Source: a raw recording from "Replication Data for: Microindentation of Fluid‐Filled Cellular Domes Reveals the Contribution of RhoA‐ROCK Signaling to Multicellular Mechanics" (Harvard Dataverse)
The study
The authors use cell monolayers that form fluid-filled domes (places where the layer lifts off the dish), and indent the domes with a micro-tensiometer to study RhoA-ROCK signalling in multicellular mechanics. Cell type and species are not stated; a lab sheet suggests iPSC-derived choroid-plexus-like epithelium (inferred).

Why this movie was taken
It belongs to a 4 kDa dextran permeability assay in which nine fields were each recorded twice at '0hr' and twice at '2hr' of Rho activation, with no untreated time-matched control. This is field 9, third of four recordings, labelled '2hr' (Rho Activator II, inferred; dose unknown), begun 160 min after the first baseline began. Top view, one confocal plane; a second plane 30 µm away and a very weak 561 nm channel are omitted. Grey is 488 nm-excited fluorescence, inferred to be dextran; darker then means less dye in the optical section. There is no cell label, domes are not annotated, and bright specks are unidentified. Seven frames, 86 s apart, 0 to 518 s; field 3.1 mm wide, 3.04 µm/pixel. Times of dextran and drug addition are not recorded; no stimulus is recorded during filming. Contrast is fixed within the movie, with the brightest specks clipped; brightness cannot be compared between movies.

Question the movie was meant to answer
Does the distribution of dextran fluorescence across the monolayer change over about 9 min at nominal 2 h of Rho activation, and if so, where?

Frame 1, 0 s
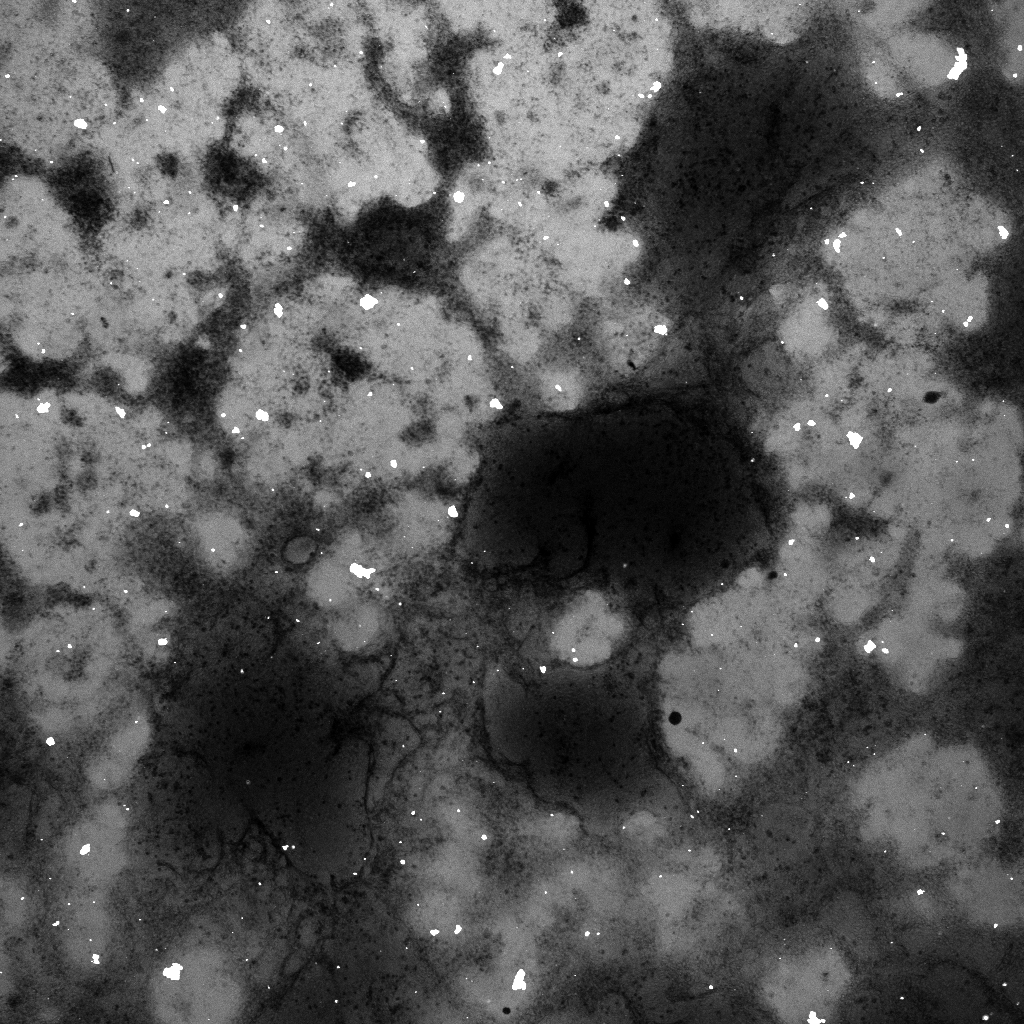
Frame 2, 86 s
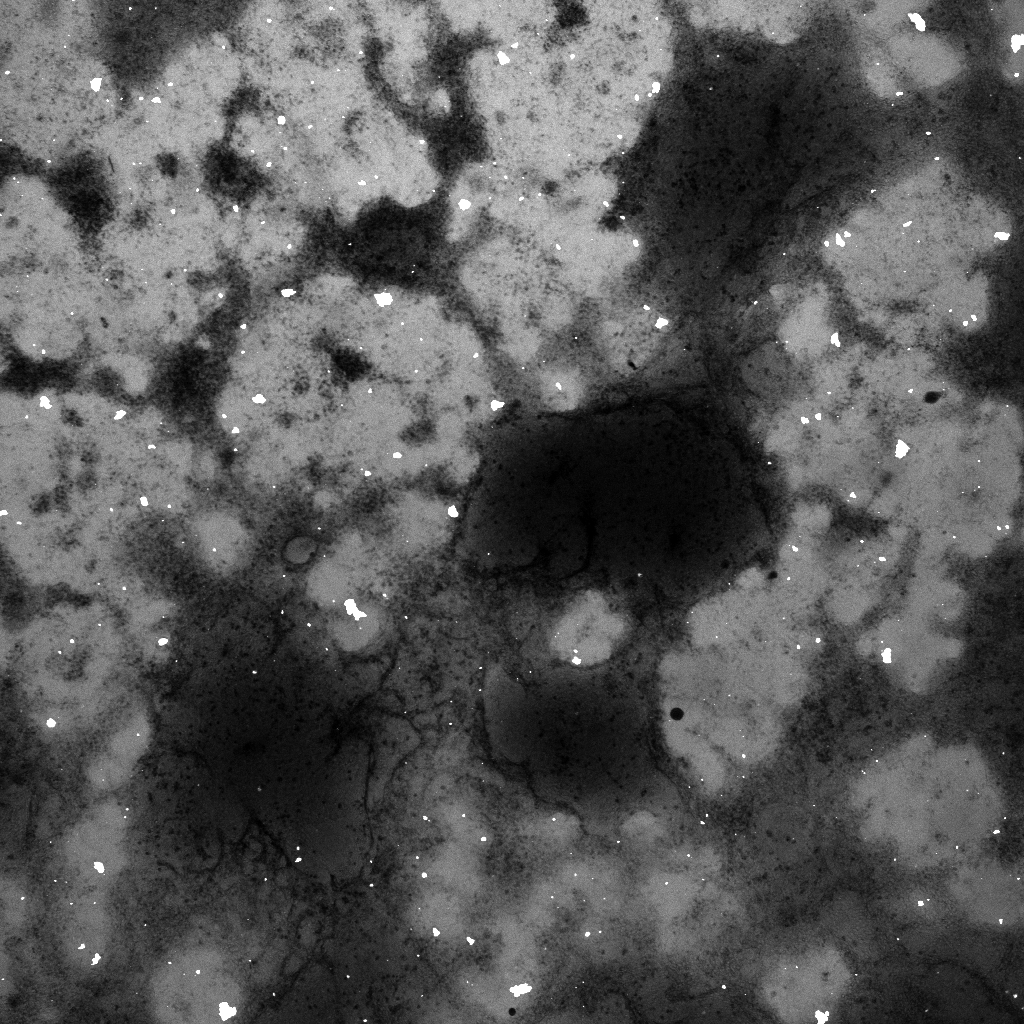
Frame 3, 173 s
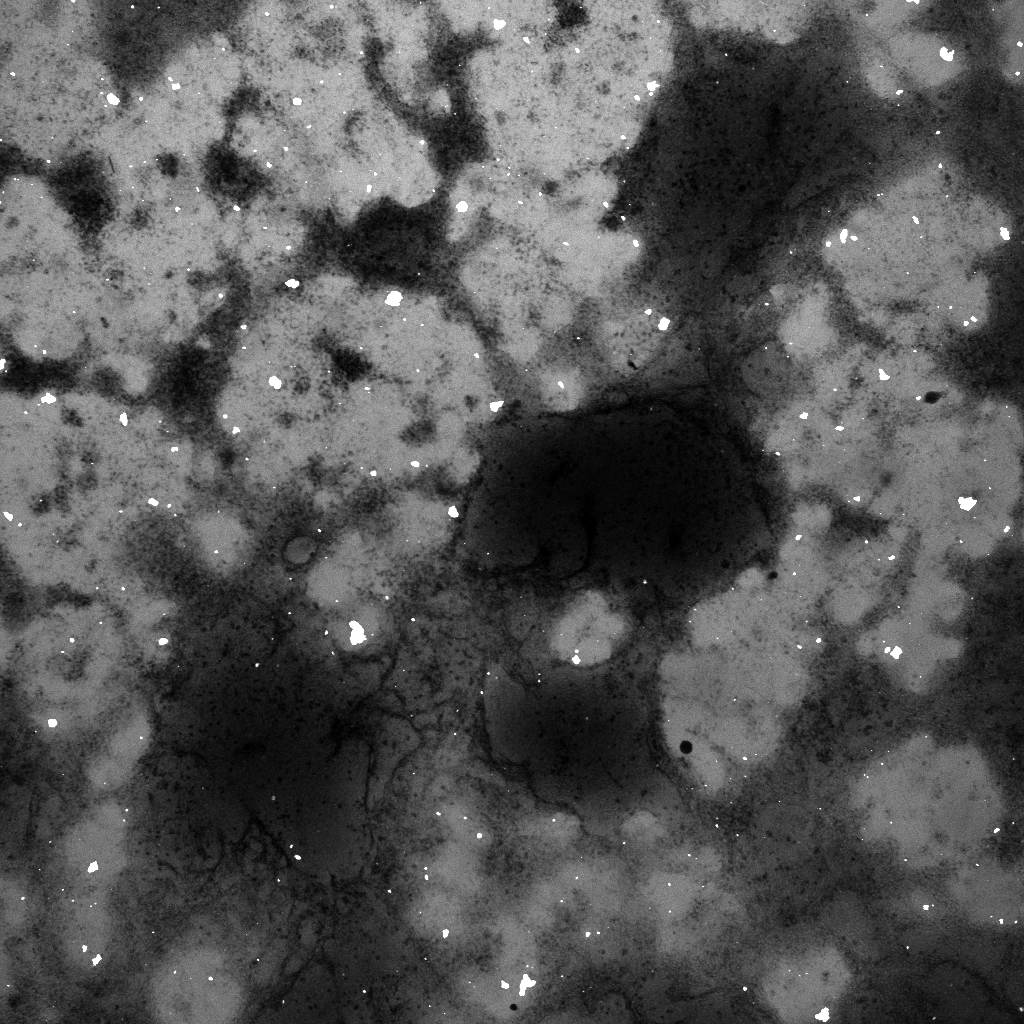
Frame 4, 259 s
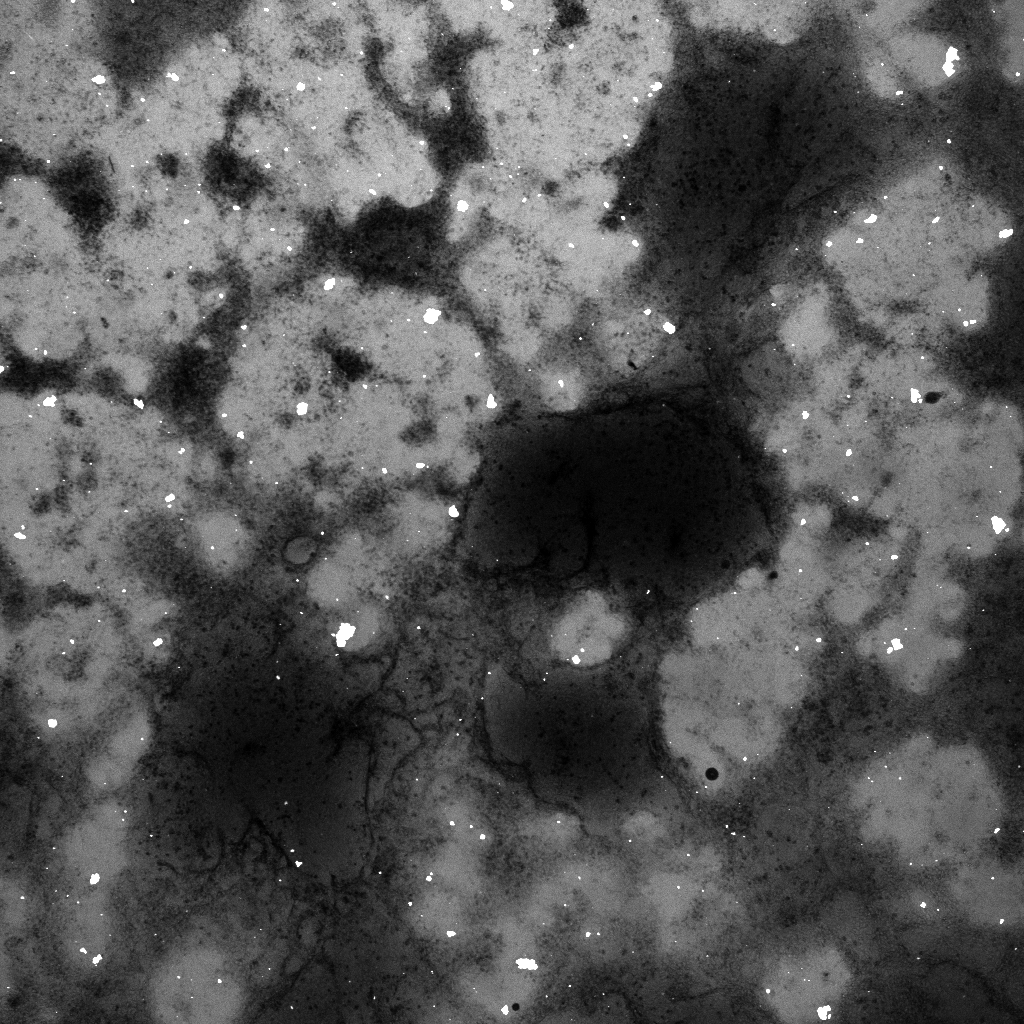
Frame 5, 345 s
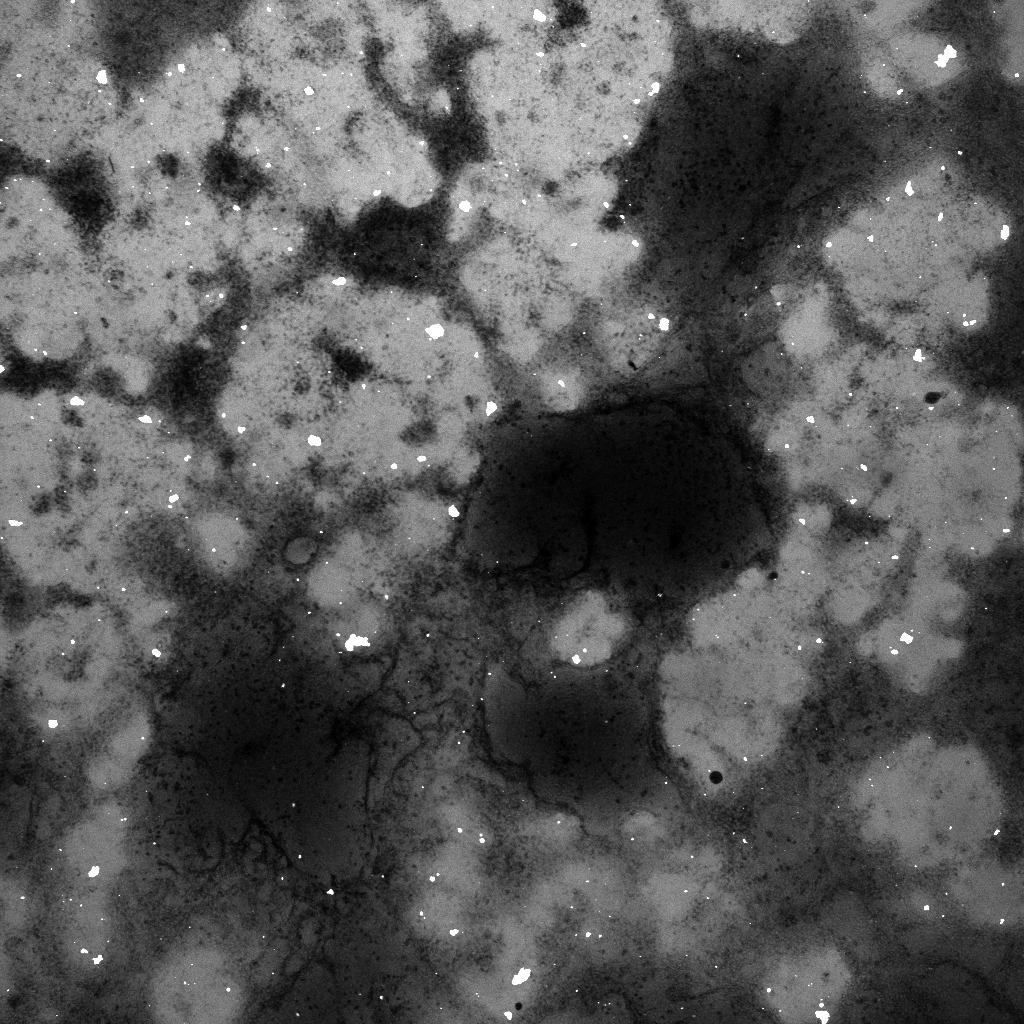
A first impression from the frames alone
Core of a folded, dye-poor area brightens while its flank dims, as if fluid beneath the layer were shifting sideways. The notes measure the dimmest part rising steadily to about 14% above its start, relative to the lobes, while a flank band falls by about 10%, with no plateau by 518 s. Dye leaking into a closed space should not darken the neighbouring tissue. A guess is that the layer sinks at the core, letting dyed medium into the optical section, and rises at the flank as trapped fluid moves sideways. The creases here but not across most of the neighbouring darkest area would fit a slack, partly emptied dome next to a taut one. Local focus drift over sloping tissue is the main rival, although a uniform drift should tend to change such slopes in the same direction.

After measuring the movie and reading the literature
Folded dome's centre brightens while its margin dims
Over nine minutes the centre of one folded, blister-like area gained dye signal, as nearly all such dark areas in these cultures did, while a broad strip of its margin lost signal for a reason, perhaps lifting of the cell sheet, that could not be tested.

Height was not measured, and no second plane, membrane label or untreated late control was available, so the cause is untested.

Domes form when an epithelium traps fluid beneath itself and lifts from the dish. Dark areas here contain little dye in the section. In one folded dark area, in 1 of 6 movies, the core rose steadily to +15% and its flank fell to -12% relative to bright lobes by 518 s. The flank change is the larger: -0.065 against +0.025 lobe units. It also survives changes in the assumed black level; the core percentage does not. The band covers about half a square millimetre, while local texture moved by only a fraction of a pixel.

Core brightening is ordinary: 22 of 23 dark areas brightened, including 6 of 6 in two pre-treatment baselines. Slow dye entry is sufficient, though sinking or focus change could contribute. A field 3 patch rose by 15% without a large neighbouring dim band.

The flank is harder to explain. Dye entry alone cannot dim it. A uniform-focus model explains 3% of the change, and adding linear tilt explains 8%, predicting -0.003 at the flank against -0.049 observed. The same tilt model recovers two thirds of the core rise, so the core is less secure. Projection is not involved, as this is one plane and every recorded frame was used; display gain, drift and specks were checked. But a single thick section cannot separate height from dye content. Local lifting is therefore an inference, at about 60%.

Several results weigh against a linked sideways fluid shift. None of 5 other movies has the large pair. Core and flank increments do not oppose each other (r=+0.34, six steps). Summed gain and loss do not balance, although brightness is not volume.

Smaller dim patches at 3.5% appear in 4 of 4 2 h movies and 0 of 2 0 h movies, but a 2.5% cut-off finds one at 0 h and a 5% cut-off loses one of the 2 h movies. More of the 2 h frames were masked. With mostly different fields and no control, no Rho effect is claimed.

Slow dome swelling and shrinking is already established (PMC10690596; PMC10329037), and fluid exchange between lumens has been modelled (PMC8445475). What is left as new is the opposite trend at core and margin of one folded area. The record does not report it; the paper could not be read. The omitted plane 30 um away is the first test, followed by labelled z-stacks in treated and untreated wells.

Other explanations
Uniform focus drift, about 5%: change as a cubic function of starting level explains R2 0.03; tissue of one starting level spans -32 to +19 x10^-3 lobe units. Stage tilt, about 7%: allowing that function to vary linearly across the field raises R2 only to 0.08 and predicts -0.003 at the flank against -0.049 observed; it does predict 0.0125 of the core's 0.0186, so tilt or focus could contribute to the core. It cannot exclude curved local focus effects. Sideways dome movement: local shift model R2 0.28, texture moved <0.4 px; unlikely. Bleaching, lamp or gain: global and normalised out. Bright specks: masked, trend required; a broad steady band is not their pattern. Dye patchiness in the medium, or loss of dye from the flank by efflux or cell-volume change: not tested; together about 20%. General dye entry explains the core but not the flank.

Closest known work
Nearest: PMC10690596 (passages opened), which states that untreated domes show slow swelling or shrinking (citing Latorre 2018, Ishida-Ishihara 2020, neither opened) and that Rho-kinase inhibition changes dome stability. Same: slow spontaneous dome volume change. Left as new: opposite dye-signal trends at core and margin of one folded area. PMC10329037 (passages opened): spontaneous volume fluctuations in patterned domes; geometry was measured there, not here. PMC8445475 (one passage opened): theory of communicating basolateral lumens exchanging water and ions; same idea as the fluid-shift reading, but no dye imaging of a folded dome. PMC6934680 (search abstract only): dome pressures of 100-300 Pa.

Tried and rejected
Texture tracking for lateral motion (first script failed; rerun): no motion that explains the band. Texture contrast for refocusing: little change, but a 4x/0.2 NA lens would hide a few um. Uniform-focus and tilted-focus models: poor fits. An earlier level-plus-gradient model gave R2 0.20 in the main movie. Core-flank increment correlation: no support for coupling. First dim-region maps included speck steps and were redone with masks; masks cover 16-28% of 2 h frames but 6-11% of 0 h frames, so the comparison is not fully even. Integrated gain and loss do not balance (+812 against -1388), though brightness is not volume.

